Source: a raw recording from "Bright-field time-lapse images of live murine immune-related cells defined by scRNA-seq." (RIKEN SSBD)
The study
The depositors filmed single live mouse cells, isolated them with an automated cell picker and profiled them by single-cell RNA sequencing, which gave each cell its type. One set covers three cell lines (T cell, leukemia, hematopoietic progenitor); the other covers primary peripheral blood mononuclear cells (CD4+ T, CD8+ T and B cells).

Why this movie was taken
It is one of many in a collection pairing label-free movies with sequencing-defined cell types, and was not chosen for any event. It shows one primary CD8+ T cell; no treatment, stimulus or control is recorded, and medium, temperature and substrate are unknown. Single-panel greyscale bright field, one focal plane, Nikon Ti2-E, 20x objective; brightness is optical contrast and depends on focus, not a reporter. 30 frames, 1 min apart, 0 to 29 min. The field is a 32 x 32 µm crop, enlarged 4x (bicubic) to 0.08 µm per pixel from 0.32 µm, so fine detail is limited. Contrast is fixed; no frames were dropped or averaged. The crop appears re-centred on the cell in each frame (inferred), so travel across the dish cannot be read.

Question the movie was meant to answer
What do the outline, size and internal bright-field texture of this cell look like over 29 min, and do they change?

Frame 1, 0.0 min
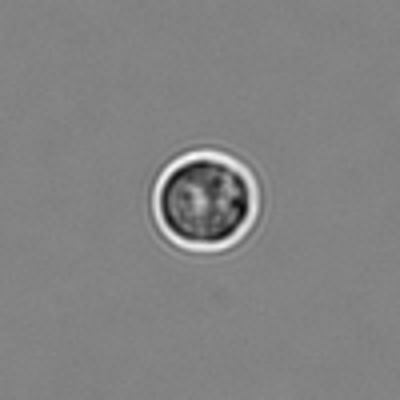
A single mouse CD8+ T cell, identified afterwards by its RNA, is being filmed. In such cells, when resting, the nucleus fills most of the volume and leaves a thin rim of cytoplasm with a few mitochondria and a small Golgi. Beneath the membrane, an actomyosin cortex, tied to it by ERM proteins, keeps the cell round and carries short microvilli, too fine to see here. Chemokines or contact with antigen can break that symmetry, so that actin pushes out a leading edge and myosin II gathers a rear uropod. The movie asks whether this cell, with no recorded stimulus, holds its shape and internal organisation for half an hour.

At the start the cell is rounded and unpolarised, with no lamellipodium, uropod or blebs. It measures roughly 7 to 8 µm across, as expected for a small, unactivated lymphocyte rather than an enlarged blast, and its smooth, sharply refracting edge suggests an intact membrane. The mottled interior probably reflects clumped chromatin with overlying organelles. A dense patch against one side, where the outline is slightly flattened, could be cytoplasm or organelles gathered beside an off-centre nucleus, or a local cortical fold; without labels or other focal planes, I cannot tell which.

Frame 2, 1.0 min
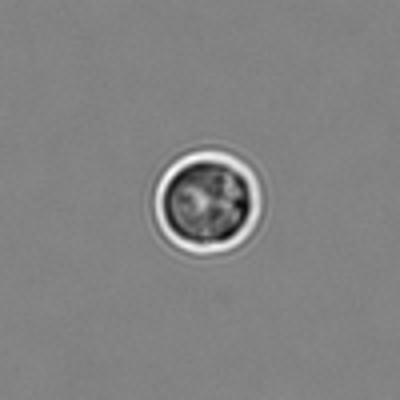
The T cell keeps its rounded, unpolarised form and its size over this first minute, so its cortex is still balancing internal pressure evenly, with no sign of protrusion or contraction toward a rear. The dense patch stays against the same side, and the larger light and dark regions keep their places around it, so the cell has barely rolled. A patch that lasts a minute fits a stable cluster of organelles or cytoplasm, though a persistent cortical fold would look the same.

Finer texture does shift: a dark spot becomes clearer between the cell centre and the patch, and the margin dents very slightly about a quarter-turn from the patch. Small organelles moving in the cytoplasm and weak cortical fluctuation could produce this, but so could a slight tilt or focus change, so I would not yet call either an event.

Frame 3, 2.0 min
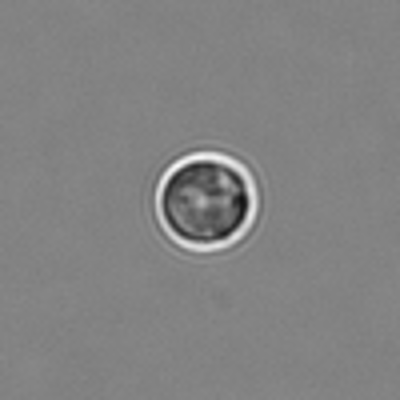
The T cell stays rounded and unpolarised, and the slight marginal dent of a minute ago has smoothed out. A dent that fills within a minute fits a cortex under tension that restores a round outline after a small fluctuation, though a slight tilt would look the same; it did not grow into a contraction or a protrusion. Any change in diameter is too small to separate from focus, so I see no evidence of swelling or shrinkage.

The dense patch keeps its place against the same side but now spreads a little along the margin. The dark spot between it and the cell centre has softened, while a dark band is clearer on the patch's other flank. The pale central region and its neighbours stay put, arguing against a large roll. Organelles shifting in the cytoplasm near the patch could probably do this, but overall internal contrast is also softer, so a small focus change may contribute.

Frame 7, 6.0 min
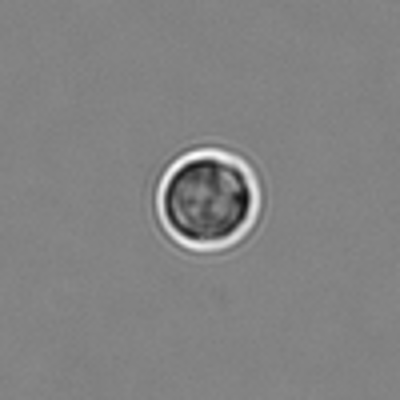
The T cell's cortex is gently restless: over these four minutes shallow dents and flat stretches appear in the outline, move or fill within a minute or two, and never deepen. They first form on one flank of the dense patch, then by 6 min that flank is rounder and a small notch sits on the other, while the margin opposite the patch stays smooth. Because the patch holds its place, whole-cell tilt now explains these dents less well than local changes in cortical tension or membrane folding, probably from actomyosin turnover. The cell's diameter does not measurably change and no leading edge or uropod forms, so this is not polarisation.

Inside, the pale centre breaks up and a dark streak crosses it around 5 min, then softens, while the pale area beside the patch and a dark spot on the far side persist. Organelles probably rearrange over or beside a stably placed nucleus, though slight focus drift could contribute.

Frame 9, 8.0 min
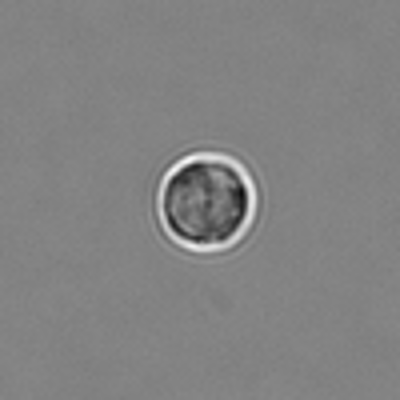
The T cell turns slightly in the plane of the dish and carries its surface relief with it. Between 7 and 8 min the dense patch, the pale area beside it and the notch all shift the same way around the margin, by about 13°, and the texture near the centre shifts with them. The flattening that seems to appear farther along the margin at 8 min is therefore the same notch, shallower and moved round, rather than a new site. A lightly attached cell could be nudged by flow or turned by its own small cortical contractions; one frame per minute cannot tell which. A dent that travels with the interior belongs to the cell surface, so a membrane fold or a locally tense patch of actomyosin cortex explains it better than shading from focus or tilt. No site becomes a leading edge or lasting rear.

The patch also stretches along the margin, and the pale area loses its sharp border. The bright rim is thinner and dimmer at 8 min while the dark interior keeps its diameter, which points to a small focus shift rather than shrinkage; that shift could also soften the internal texture.

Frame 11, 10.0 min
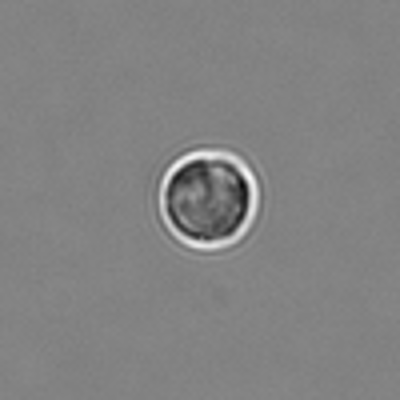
The T cell keeps the same crease rather than forming a new dent. The shallow notch at 10 min, a little under a quarter-turn from the dense patch, is the one seen at 6 to 8 min: it has stayed in register with the interior as the cell turned, and now looks slightly deeper, though still only about 0.1 µm. A dark band, already present at 8 min, curves from the notch toward the cell centre by 10 min. The pairing suggests a membrane fold held by local cortical tension, or a cleft in the nucleus lying beneath; bright field cannot distinguish them. On the patch's opposite flank, a slightly flat stretch lasts through all three frames, so some cortical deformations outlive a minute or two.

The pale area beside the patch regains a sharp border at 9 min, then softens a little, so its blurring at 8 min was probably focus rather than its contents spreading. The brighter rim and unchanged diameter argue against shrinkage. Pale spots near the centre merge and separate between frames, which organelle movement or focus could explain.

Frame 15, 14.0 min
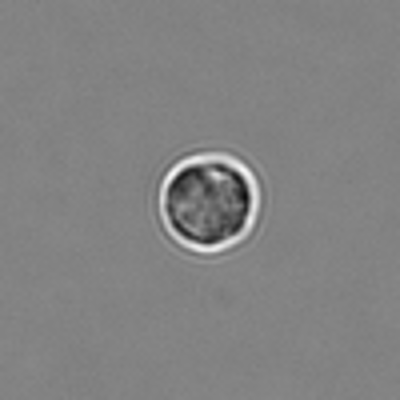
The T cell now holds two cortical deformations, one on each flank of the dense patch, instead of quickly erasing them. The flat stretch present since about 8 min dips into a shallow concavity around 12 min, then opens into a broader, straighter facet by 14 min, leaving the neighbouring margin faintly angular. On the other flank, the crease looks faint at 11 min but never fills; it is clear at 12 and 13 min and broadens by 14 min. Both are only about 0.1 µm deep, and both move round with the cell as it turns a further 10° or so in the same direction. Locally contracted cortex or stable membrane folds could produce this. With the diameter changed by no more than about 1% and no protrusion opposite, neither is a uropod.

The dark band below the crease persists to 12 min, then shortens to a spot deeper inside while the crease remains, so band and crease are not tightly coupled. The adjacent pale area becomes compact and bright, perhaps a vesicle or organelle-poor cytoplasm, though focus could sharpen it. The dense patch stays between the two deformations, so the cell has turned in the plane without a large roll.

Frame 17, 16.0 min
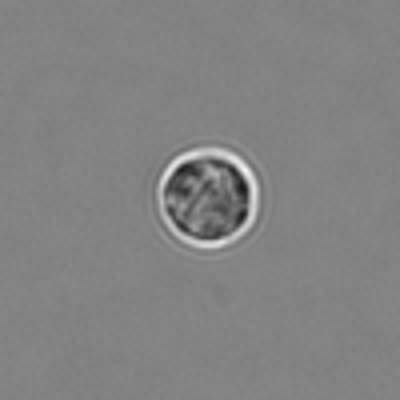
The T cell's facet sharpens and then releases. On the dense patch's flank, the stretch flattened since about 8 min becomes a distinct notch at 15 min, then is almost gone by 16 min, and the crease on the other flank also fades, leaving a nearly round outline. Slow build-up and loss within a minute would fit a local actomyosin contraction that relaxes, letting membrane tension and internal pressure push the cortex back out; a fold snapping open would look similar. The evidence for a true release is weakened because the rim dims and thins in the same minute and the dark body reads about 2% wider, so a focus step or a small roll out of the plane may have rounded the outline. Either way, no uropod forms.

The interior changes more between 15 and 16 min than in any earlier minute. The compact pale area beside the patch spreads and dims, and a straight dark streak about 3 µm long appears across the cell. It could be a nuclear cleft, a surface fold, an elongated organelle, or a structure simply brought into view. The patch keeps its side, though a pale gap now divides its lower margin.

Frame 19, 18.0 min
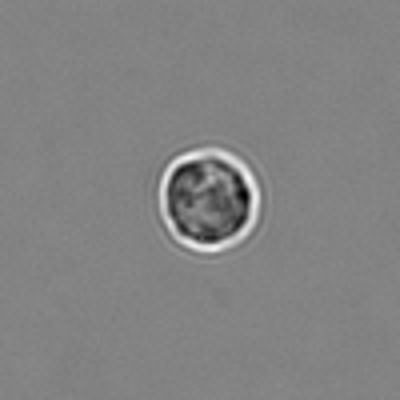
The T cell's cortex becomes uneven again within two minutes of its near-round state, so that smoothing was a pause rather than a return to rest. The outline is still nearly round at 17 min, with a slight flattening where the pale gap cuts the dense patch's margin. By 18 min it is faintly polygonal: straight stretches flank the patch, a shallow dent lies on the far side, and the patch itself sits behind a blunt corner. Several sites deforming together probably reflect patchy actomyosin tension or membrane folding. The rim is also brighter, but a uniform focus change would not produce facets; a slight tilt could contribute. The corner is not a growing protrusion, and no front or rear forms.

The patch condenses into a darker spot at 17 min, and the gap closes by 18 min. Meanwhile the straight streak shortens, then becomes a bent band toward the far side. Such rapid change makes a fixed nuclear cleft less likely than a fold or mobile organelle, unless focus explains it.

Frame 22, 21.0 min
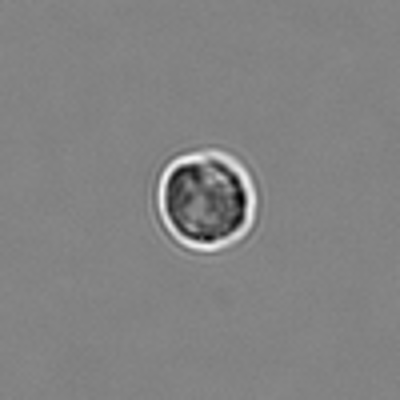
The T cell begins to present a smaller profile while its surface relief sharpens. Its dark body narrows from about 6.8 µm at 18 min to 6.5 µm at 21 min, roughly 3%, more than the earlier frame-to-frame scatter. The rim becomes brighter and no side alone accounts for the loss, so the cell may be losing a little volume or rounding up taller; a slow focus drift remains possible. No front or uropod forms.

Over the same minutes the outline about a quarter-turn from the dense patch steps in slightly at 19 min, then forms a distinct notch at 20 min that persists at 21 min, about 0.15 to 0.2 µm deep. Relative to the rest of the cell, this is the place where the earlier crease lay, so an old membrane fold or tense cortical site has probably deepened rather than a new one forming. The shallow dent opposite the patch smooths away, while the patch keeps its blunt corner and the margin on its other flank flattens most clearly at 20 min. Inside, the bent band breaks down into softer dark spots, a broader pale area occupies the centre and the patch stretches along the margin again; mobile organelles, changing folds or focus could explain this.

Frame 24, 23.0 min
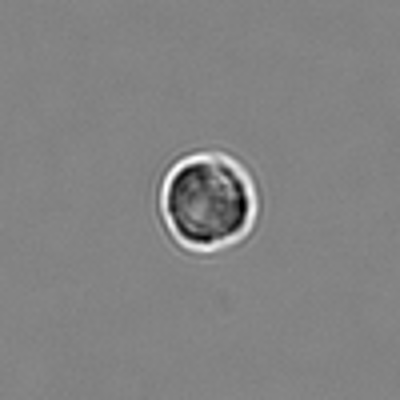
The T cell continues to narrow and rocks back slightly in the plane. The dark body is now about 6.4 µm across, some 5 to 6% less than at 18 min, and the interior and margin together turn by about 7° opposite to the earlier turn. Mild volume loss or a taller, more rounded cell could reduce the profile; a focus change is not excluded. No front or rear emerges.

The notch about a quarter-turn from the dense patch becomes less marked on the outer outline by 23 min, but a break in the bright rim and the dark margin stays at the same place, so its crease survives. On the patch's other flank, the flat stretch dips into a shallow concavity, where the facet of 12 to 15 min had lain relative to the rest of the cell. One site easing while another deepens cannot come from a uniform focus shift; local actomyosin tension, folding membrane or a slight tilt could do it. Return to the same two places suggests that lasting features of the cortex or underlying organelles set where the surface gives way.

Inside, the patch becomes more compact, and a thin dark arc sharpens parallel to the margin on the side away from the notch. It may mark the nuclear border under a thin cytoplasmic rim, but could be a diffraction fringe.

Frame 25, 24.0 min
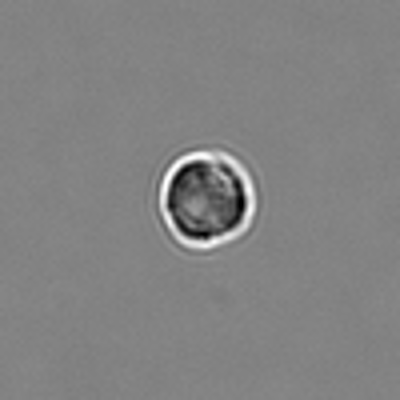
The T cell mostly holds its shape over this minute, so its cortex is in one of its slower phases. The concavity on one flank of the dense patch persists and looks slightly straighter and better defined, with a small step where it meets the rounder margin. Sustained local actomyosin tension or a stable membrane fold could hold it there. On the other flank, the break in the rim and margin remains, so the crease survives. The one-minute change in diameter is too small to read alone, but at just under 6.4 µm it continues the slow narrowing since 18 min. No front or rear forms.

The interior is also largely stable: the compact patch, pale centre and thin arc all keep their places, arguing against a roll. The arc's persistence fits a nuclear border beneath a thin cytoplasmic rim, but a diffraction fringe would also persist at steady focus. Pale spots beside the patch line up into a more continuous streak, a change small enough to be organelle movement or focus.

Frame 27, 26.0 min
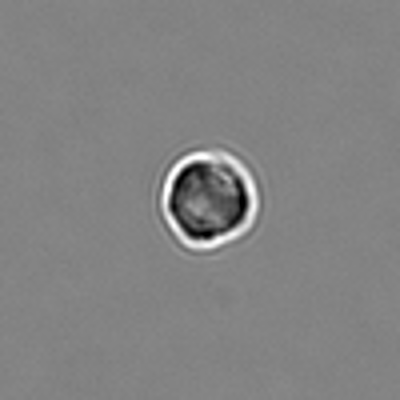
The T cell becomes more angular as its profile goes on shrinking slightly. Its dark body is now about 6.3 µm across, 7 to 8% less than at 17 to 18 min, with a darker interior margin and a brighter rim. That fits a denser cell that has lost some volume, or a taller one, although a focus shift contributes in an unknown amount. Excess membrane over a smaller volume would be expected to fold, so the loss and the facets may be linked.

The concavity on one flank of the dense patch deepens slightly, while the previously rounded margin beyond it straightens by 25 min and becomes a clear facet by 26 min. Between them lies a blunt corner backed by dark material. The corner probably remains where the margin on both sides has drawn inward, rather than being pushed out, since the whole profile is smaller and no thin leading edge appears. Patchy actomyosin tension could also do this. It is too early to call the corner a uropod.

The thin arc beneath the new facet breaks up into a dark spot as the margin flattens, weakening my reading of it as a stable nuclear border. The patch, pale centre and crease stay put, and the interior changes much less from minute to minute than in the first 20 min, so organelle movement or rocking has quietened.

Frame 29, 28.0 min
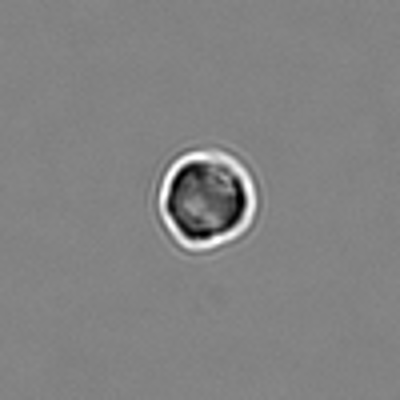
The T cell keeps the asymmetric outline it had reached by 26 min, so its cortex is now holding a shape rather than cycling through new ones. The narrowing has also levelled off, with the dark body steady at about 6.3 µm. The facet, the blunt corner and the concavity toward the dense patch all persist through 28 min; the facet dips slightly at its far end, and the concavity keeps its depth of about 0.2 µm. Sustained local actomyosin tension or stable membrane folds could hold this form. The corner neither lengthens nor narrows and no leading edge forms opposite it. Two minutes of persistence therefore does not make it a uropod, though a very early, weak polarisation cannot be excluded.

Inside, the patch, pale centre and dark material behind the corner stay put, and the texture barely changes from frame to frame, so the nucleus and main organelles probably have not shifted much. A cell settled more firmly on the dish would look this still, as would one whose internal activity has fallen. The pale streak beside the patch breaks into smaller spots, a change small enough for organelle movement or focus. The break in the margin remains, consistent with a surviving crease.

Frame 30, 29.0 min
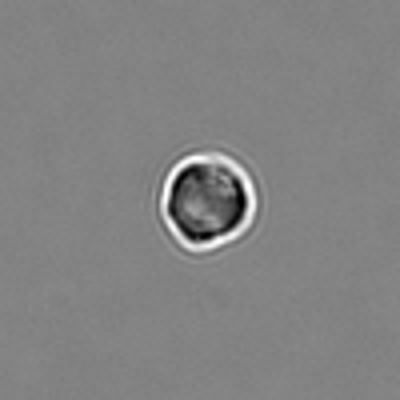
The T cell ends the movie still holding its uneven outline. The facet and the blunt corner have lasted about three minutes, the concavity beside them at least six, and the crease on the dense patch's other flank is still there. No lengthening tail or opposing leading edge appears, so a uropod remains unsupported, and the recording stops too soon to show whether the corner would relax. The patch, pale centre and marginal break keep their places, with only small changes in the fine spots near the break.

Over 29 min, then, this CD8+ T cell stays compact, without blebs, swelling, spreading or sustained polarisation, but it does not quite keep its size: its dark body, near 6.8 µm at 17 to 18 min, ends at about 6.3 µm. Mild volume loss, a taller cell or focus drift could each contribute. Its surface relief is shallow, at most about 0.2 µm, and much of it belongs to two places that persist or return as the cell turns to and fro, probably folds or locally tense cortex rather than dents arising at random. The interior shifts through the first 20 min and is nearly still at the end, although bright field cannot fully separate organelle movement from focus or tilt.

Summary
A small T cell keeps its shape by balancing internal pressure against membrane tension and a contractile actomyosin cortex. This CD8+ T cell starts compact, round and unpolarised (0 min). It turns slightly in the plane of the dish, by 30 to 40° one way over the first 15 min, including about 13° between 7 and 8 min, and 10 to 15° back by 23 min. Two shallow deformations turn with it, one on each flank of the dense patch. One is a crease visible from about 5 min, faint at 16 min, deeper at 20 to 21 min and still present at 29 min. The other is a facet at 8 to 14 min, a notch at 15 min, almost gone at 16 min, and a concavity again from about 23 min. From 26 min a second facet leaves a blunt corner that persists. From 18 to 26 min the cell's profile narrows by 7 to 8%, and its interior then becomes unusually still. No bleb, leading edge or definite uropod appears. Without labels, actomyosin's role is inferred.

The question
The movie answers the question for outline and profile, and partly for interior. The outline goes from round (0, 16 min) to angular (29 min), but the relief is shallow, at most about 0.2 µm, less than one original camera pixel; persistence over many frames is what makes it credible. The dark body measures 6.8 µm at 0 min, 6.6 to 6.8 µm until 18 min, then falls to about 6.3 µm by 26 min and stays there, with about 15% less area. Earlier changes in rim brightness did not shift the diameter this much, so focus alone is unlikely, though not excluded. If the cell stayed spherical, volume fell by about a fifth; if it became taller, volume may not have changed. The interior stays mottled with a lasting dense patch. Its largest change, at 16 min, coincides with a focus step or roll.

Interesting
1. Deformation returns to the same two places on the cell, either side of the dense patch. Membrane folds, locally tense cortex or an underlying organelle could fix these places. Confidence in the persistence is moderate, in the cause low. Label membrane, F-actin, DNA and centrosome, and follow each place in three dimensions.

2. The profile narrows as the outline turns angular and the interior stills. Mild volume loss with folding of excess membrane, firmer settling on the dish, or declining health could do this. Early apoptotic shrinkage in other cells typically starts 30 to 120 min after the stimulus (PMC3901126), but nothing here reports viability. Confidence in the narrowing is fairly high, in its meaning low. Film longer with a volume measure and viability dye, at controlled osmolarity.

3. The cell remains unpolarised and nearly motionless. In other work, most human T cells are spherical without chemokine and polarise once SDF-1 is added (PMC3619129). Another CD8+ T cell from this collection pushes out a large protrusion within 6 min, and a B cell also reshapes more, so this cell is quiet by comparison. Whether it is resting or impaired is unknown; adding chemokine to such cells would test it.

